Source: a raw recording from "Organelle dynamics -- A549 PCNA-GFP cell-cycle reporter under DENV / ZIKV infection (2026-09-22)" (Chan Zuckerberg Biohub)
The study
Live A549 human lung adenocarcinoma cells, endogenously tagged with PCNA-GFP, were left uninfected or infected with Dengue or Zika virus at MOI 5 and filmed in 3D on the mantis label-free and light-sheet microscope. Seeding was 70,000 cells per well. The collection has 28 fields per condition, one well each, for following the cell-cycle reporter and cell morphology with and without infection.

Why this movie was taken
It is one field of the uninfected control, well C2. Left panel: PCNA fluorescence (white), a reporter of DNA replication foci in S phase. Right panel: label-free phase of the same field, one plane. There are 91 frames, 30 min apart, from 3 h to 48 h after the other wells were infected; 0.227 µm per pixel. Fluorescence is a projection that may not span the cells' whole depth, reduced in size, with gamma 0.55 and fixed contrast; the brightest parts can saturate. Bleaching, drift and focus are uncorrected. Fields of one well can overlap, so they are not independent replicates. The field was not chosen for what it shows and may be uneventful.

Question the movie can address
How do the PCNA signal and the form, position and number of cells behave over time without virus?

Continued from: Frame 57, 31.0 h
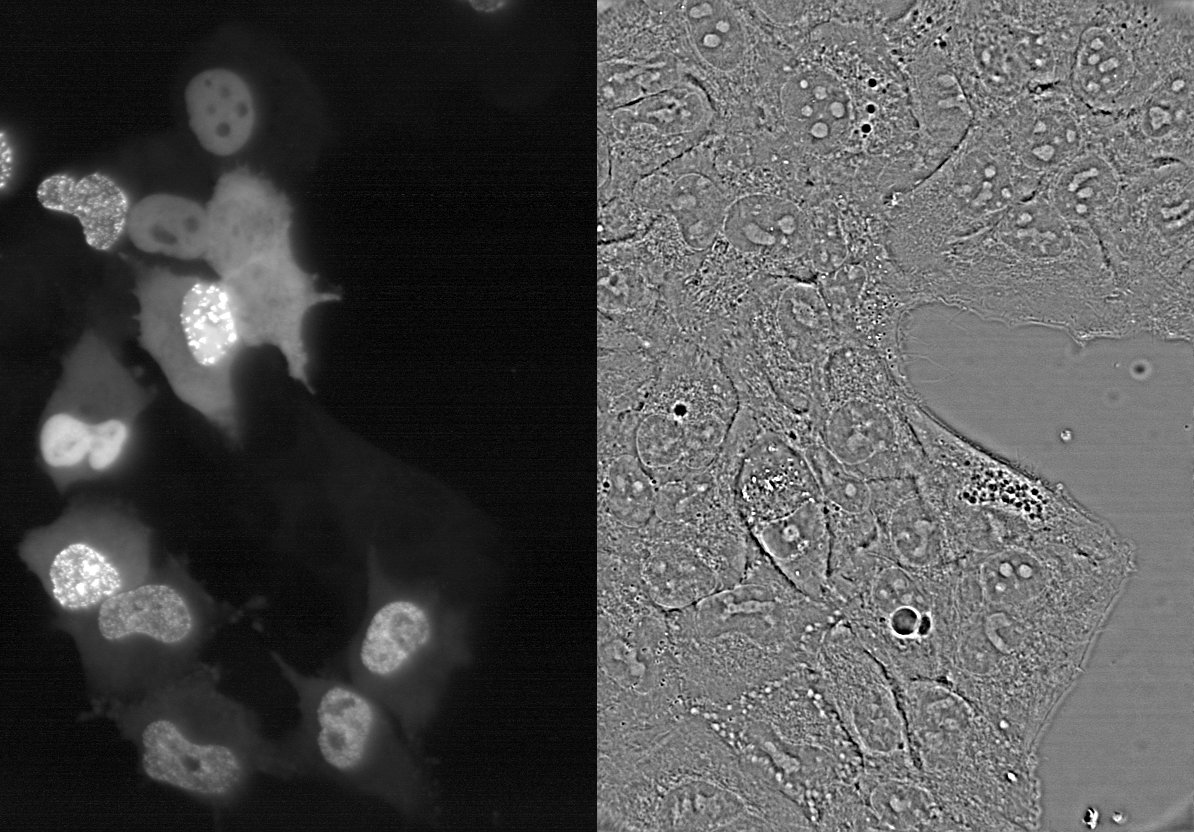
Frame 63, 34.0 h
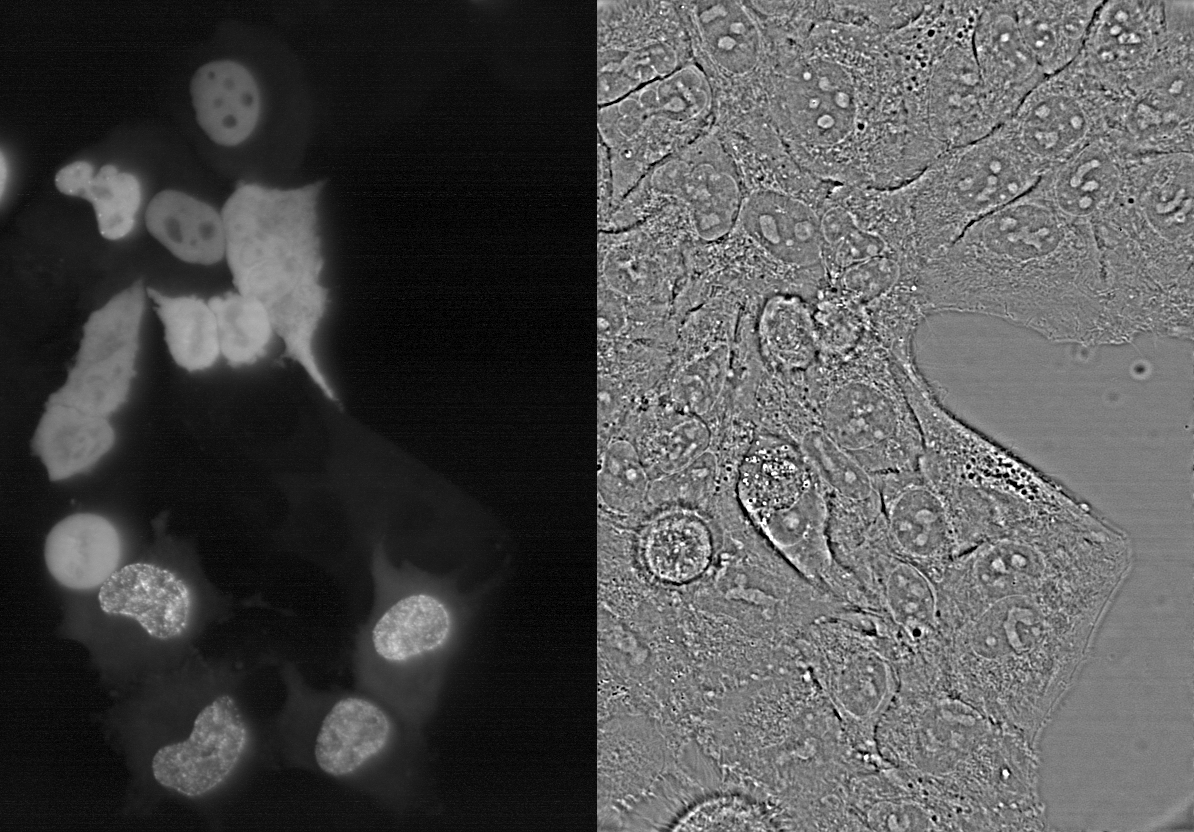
Three cells that finished long S phases now enter mitosis in turn. The brightest cell's two-lobed daughter is a sphere with dispersed PCNA at 31.5 h, about 1.5 h after its last spots, and has divided by 32.0 h. The early pair's lagging sister loses its clusters between 31.0 and 31.5 h, rounds at 33.5 h and is two cells by 34.0 h. The first daughter's probable sister keeps foci until 32.5 h, has a few spots at 33.0 h and is a sphere by 34.0 h. Slow replication is thus followed by short G2, which argues against lasting checkpoint arrest.

The early pair entered S about 8 h apart and mitosis about 7 h apart, so most of their asynchrony arose before replication. The brightest cell's daughters instead widened a 0.5 h gap to 2.5 h.

The dim lobed nucleus of an upper neighbour passes from coarse foci to nearly smooth PCNA by 34.0 h, approaching G2. The four lower daughters still replicate. The elongated cell's daughters remain smooth, and the twin's daughters still lack clear nuclear enrichment.

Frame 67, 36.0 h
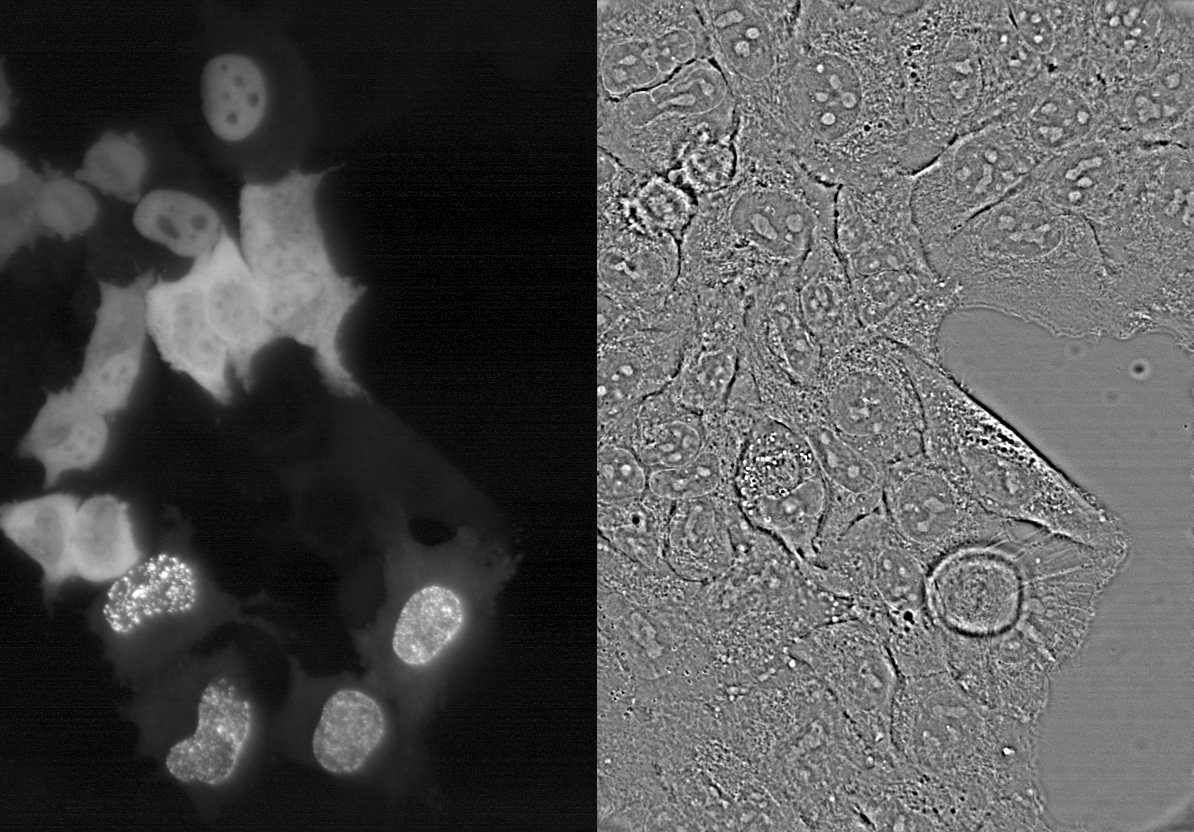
Another cell goes from last replication foci to division: the lobed upper neighbour. Its final PCNA spots clear by 34.5 h, and by 35.5 h PCNA has spread through a contracting body, so the nuclear envelope has broken down. By 36.0 h it has two knobbly daughters. This short G2, about 1.5 h again, now extends to another tagged cell.

The brightest cell's second daughter splits by 34.5 h with darker chromatin bands, blebs at 35.0 h and is flattening by 36.0 h. In the early pair's newest daughters, the re-formed nuclei are at first dimmer than the cytoplasm, then nearly match it, which suggests gradual PCNA re-import. The twin's daughters still show little enrichment 9 h after birth.

Both left-hand lower daughters coarsen their foci into clusters, fitting later S phase; the other two keep finer ones. A weakly tagged cell at the sheet edge rounds up by 36.0 h, probably entering mitosis, with retraction fibres still reaching the free margin. The elongated cell's daughters remain smooth.

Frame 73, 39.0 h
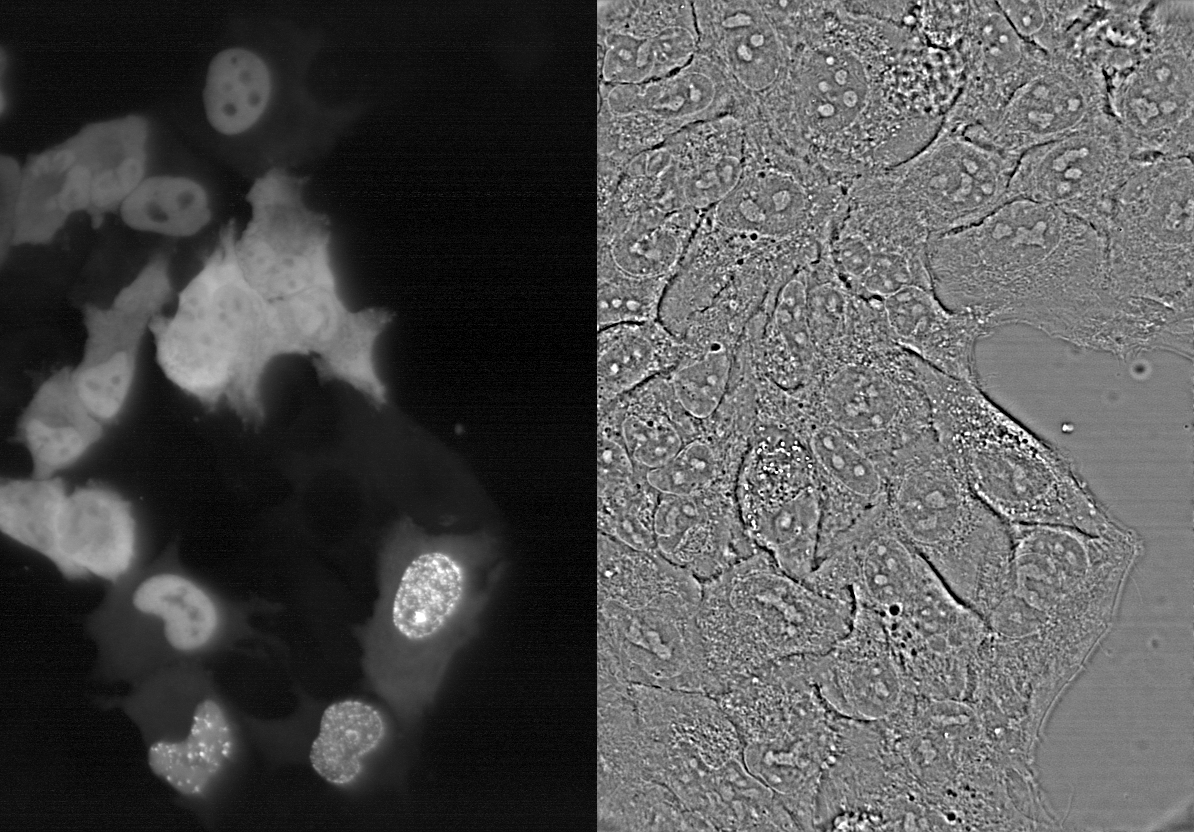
Replication ends abruptly in the upper left-hand lower daughter. Its nucleus is still full of large PCNA clusters at 36.5 h and wholly smooth, with nucleolar gaps, at 37.0 h, so nearly all visible clamps were unloaded within 30 minutes, as fast as in the early pair's lagging sister. The nucleus stays smooth and the cell flat at 39.0 h, so its G2 is at least 2 h, slightly longer than the 1.5 h common here.

Its lower neighbour's foci thin into separate clusters, nearing the end of S, while the upper right-hand cell's coarsen. The fourth keeps fine foci.

The lobed neighbour's daughters flatten and rebuild their nuclei unevenly. One has a lobed nucleus; the other, by 38.5–39.0 h, has a main nucleus plus several small ones that also take up PCNA. These are probably micronuclei or nuclear fragments left by a faulty chromosome segregation, though the chromosomes themselves are not labelled.

The sheet-edge sphere was mitotic: it split by 36.5 h, and its daughters have flattened, one spreading along the free margin. Another weakly tagged cell rounds at 38.0 h and is knobbly by 38.5 h, probably dividing. In the narrow pair below, one nucleus gains PCNA contrast, consistent with continued import. The elongated cell's daughters remain without foci about 34 h after birth, favouring quiescence or very long G1.

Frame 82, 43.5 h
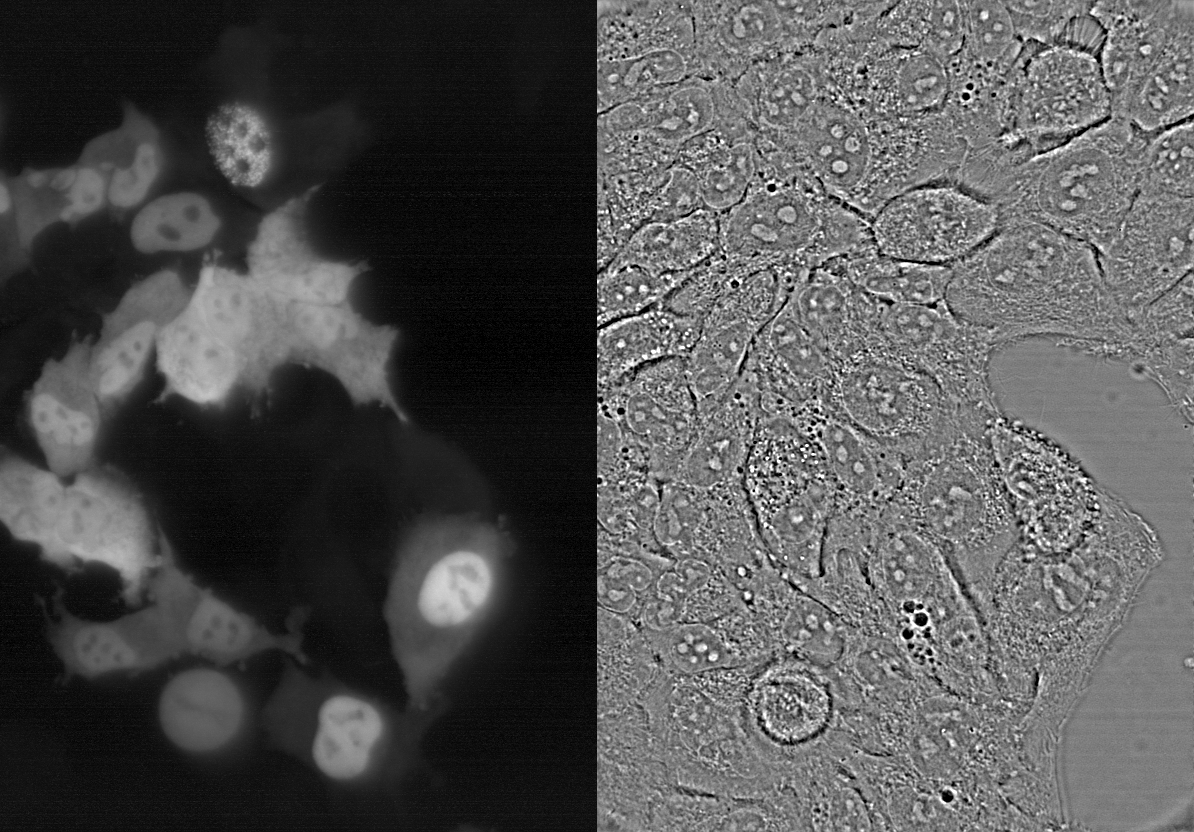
The lower families all complete replication, and the cells ahead enter mitosis. The upper left-hand daughter is a sphere at 39.5 h and two cells by 40.0 h, after a G2 of 2.5–3 h, and its daughters regain faint nuclear PCNA by 42.0 h. Its lower neighbour clears its clusters by 39.5 h and is a sphere by 43.0 h, after about 3.5 h of G2. A darker band across the dispersed PCNA at 43.5 h is probably its metaphase plate.

On the right, foci coarsen, become sparse and vanish as clamps are unloaded: the upper nucleus keeps about one spot at 41.0 h, and the lower is smooth by 42.5 h. Both are now in G2. Entry and exit each spanned about 6 h across the four, consistent with S phases near 14 h.

One of the two long-smooth nuclei, an elongated-cell daughter, gains foci between 42.0 and 42.5 h, more than 37 h after birth. Its wait was therefore a very long G1 or a reversible quiescence; its sister stays smooth. The small nuclei in the lobed neighbour's daughter persist and concentrate PCNA, so their envelopes can import.

At the sheet's margin, a weakly tagged cell rounds by 41.0 h and is two knobbly cells by 41.5 h.

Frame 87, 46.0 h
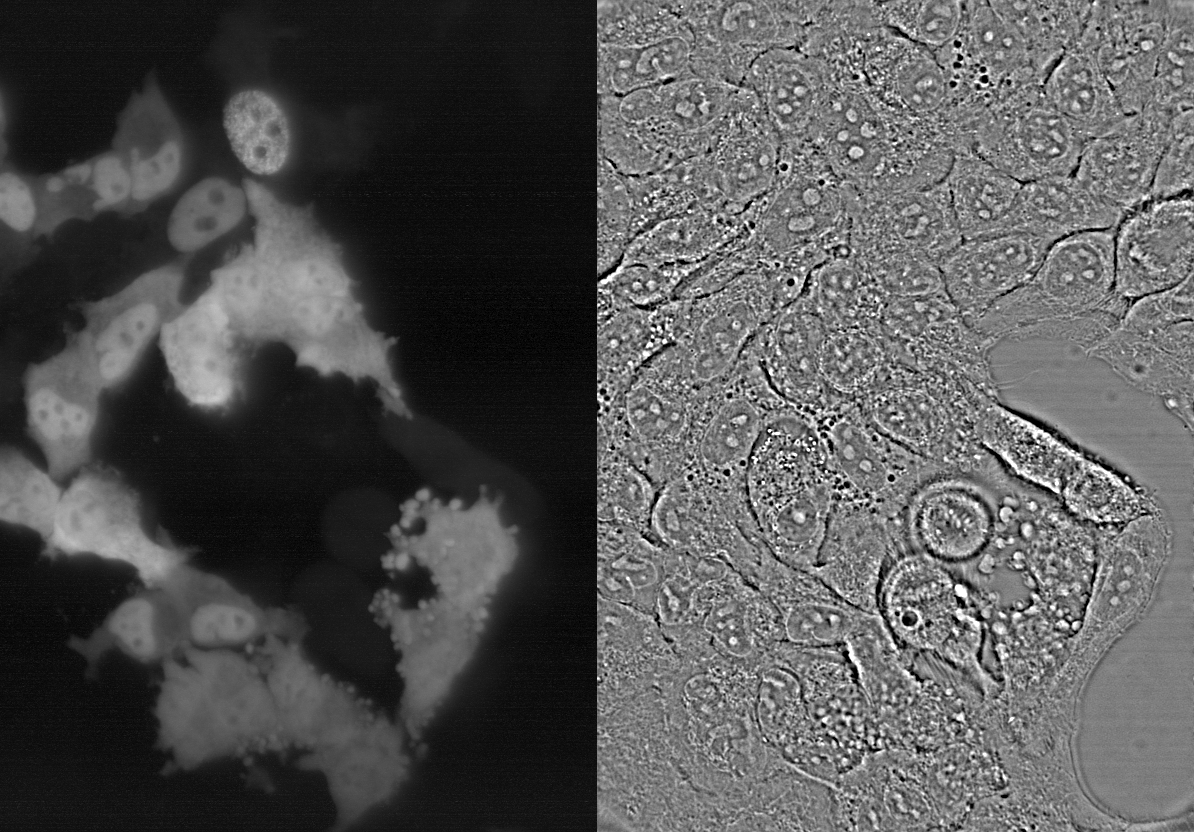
The last three of the four lower daughters divide, completing a second generation, but they spend different times in G2 and mitosis. The left-hand sphere keeps its PCNA dispersed through 44.5 h and becomes two cells by 45.0 h, about 2 h after rounding, perhaps because its chromosomes aligned slowly. The lower right-hand cell goes from an intact nucleus at 44.0 h to dispersed PCNA at 44.5 h and a knobbly pair at 45.0 h. The upper right-hand cell keeps its nuclear PCNA until 44.5 h, disperses it by 45.0 h, roughly 4 h after its last spot, and splits by 45.5 h. G2 here therefore runs longer and more variable than the usual 1.5 h.

Its daughters flatten by 46.0 h with large blebs, probably from a weakly anchored cortex during respreading; stress cannot be excluded. The daughters born by 40.0 h gain nuclear PCNA, consistent with re-import.

The late-starting elongated-cell daughter still replicates; its probable sister stays smooth. Weakly tagged cells within the crowded sheet also round up, so crowding has not stopped mitotic entry.

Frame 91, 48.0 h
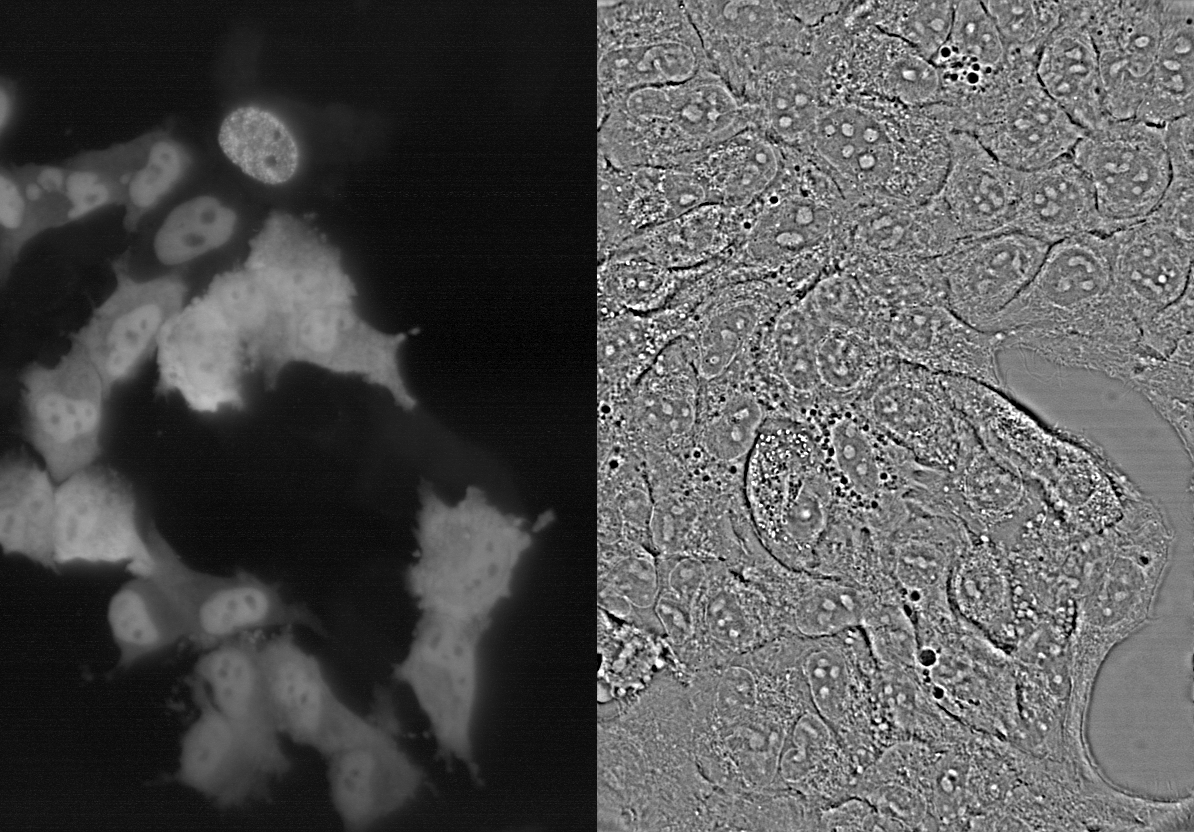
The final births give way to respreading and nuclear rebuilding. The blebs on the right-hand pair shrink from 46.5 h and are nearly gone by 48.0 h. That transience fits cortex re-anchoring as the daughters flatten, and weakens the stress alternative I left open. Their nuclei show only faint PCNA and nucleolar gaps. In the lower cluster, whose cells were probably born at 45.0 h, nuclear contrast returns from 47.0 h and is clear by 48.0 h, consistent with PCNA re-import within 2–3 h. The older, brighter daughters above still show little nuclear enrichment, so recovery still differs between lineages.

The late-starting elongated-cell daughter keeps dense, fine foci 5 h after entry, as expected in these long S phases; its probable sister remains smooth.

Two weakly tagged cells that were rounded beside the blebbing pair give way to smaller cells by 46.5 h, then flatten, so at least one probably divided. Another rounds at the sheet's left edge by 47.5 h and is knobbly by 48.0 h. Without virus, the nearly closed sheet is still proliferating as the recording ends.

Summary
PCNA clamps load onto DNA in S phase, unload when replication ends, disperse through the cell at mitosis and are re-imported by the daughters. This uninfected A549 field ran that cycle asynchronously for 45 h. Two tagged cells divided by 5.0 h, and the lower replicating pair followed by 17.0 and 19.5 h. The early knobbly pair entered S near 10 and 18 h and divided by 27.0 and 34.0 h. The brightest cell's daughters entered S near 16 h and divided by 32.0 and 34.5 h. All four lower daughters began replicating between about 23 and 29 h, finished between 37 and 43 h, and divided between 40.0 and 45.5 h. Tracked S phases lasted roughly 12.5–17 h, while G2 took about 1–4 h. One of the long-smooth nuclei entered S only by 42.5 h. A lobed neighbour replicated from 18.5 to about 34 h and divided by 36.0 h, and one of its daughters was left with several small nuclei. Meanwhile spreading, migration and division, including in weakly tagged cells, turned loose islands into a nearly continuous sheet.

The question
The movie answers this partly. Without virus, PCNA passes through smooth, focal and dispersed states, as 14.5, 31.0 and 39.0 h show, and daughters rebuild nuclear signal at different rates. Cells round, divide, respread and advance over open substrate. Clearly tagged cells rise from six at 3.0 h to about twenty-two at 48.0 h: eighteen descend from the original six, and the rest come from cells that entered the field. None of those six lineages lost a cell to visible death. The sheet crowds but still divides, leaving one open gap. Small extra nuclei appear here without infection, so they cannot by themselves be read as a viral effect. One field, a tagged subset, single-plane phase and cells crossing the edges prevent population rates, and any effect of infection needs the infected wells.

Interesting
1. Long S phases recurred in separate lineages, about twice the 7.2 h of a PCNA reporter line in HeLa cells, while G2 stayed near that line's 2.2 h [PMC3447815]. One cell in another field of this well also replicated for about 16.5 h. Replication may be slow without lasting arrest, or tagging or light exposure may slow it. The duration is fairly sure, the cause unknown. EdU/BrdU timing and DNA-fibre assays in tagged and parental cells, with and without imaging, would test this.

2. Sisters entered S up to 8 h apart, and one elongated-cell daughter waited more than 37 h while its sister stayed smooth to the end. Different inherited CDK2 activity or p21 could explain this. I am confident about the delays and the lineage; the cause is a guess. A CDK2 reporter with p21 staining would test it.

3. In the early pair's lineage, daughters born at 27.0 and 34.0 h remain bright throughout the cell at 48.0 h. High PCNA, slow import or weak nuclear retention could explain it, but cell thickness in the projection could mask the nucleus. I am moderately sure. Optical sections, FRAP and an independent NLS reporter would separate these.

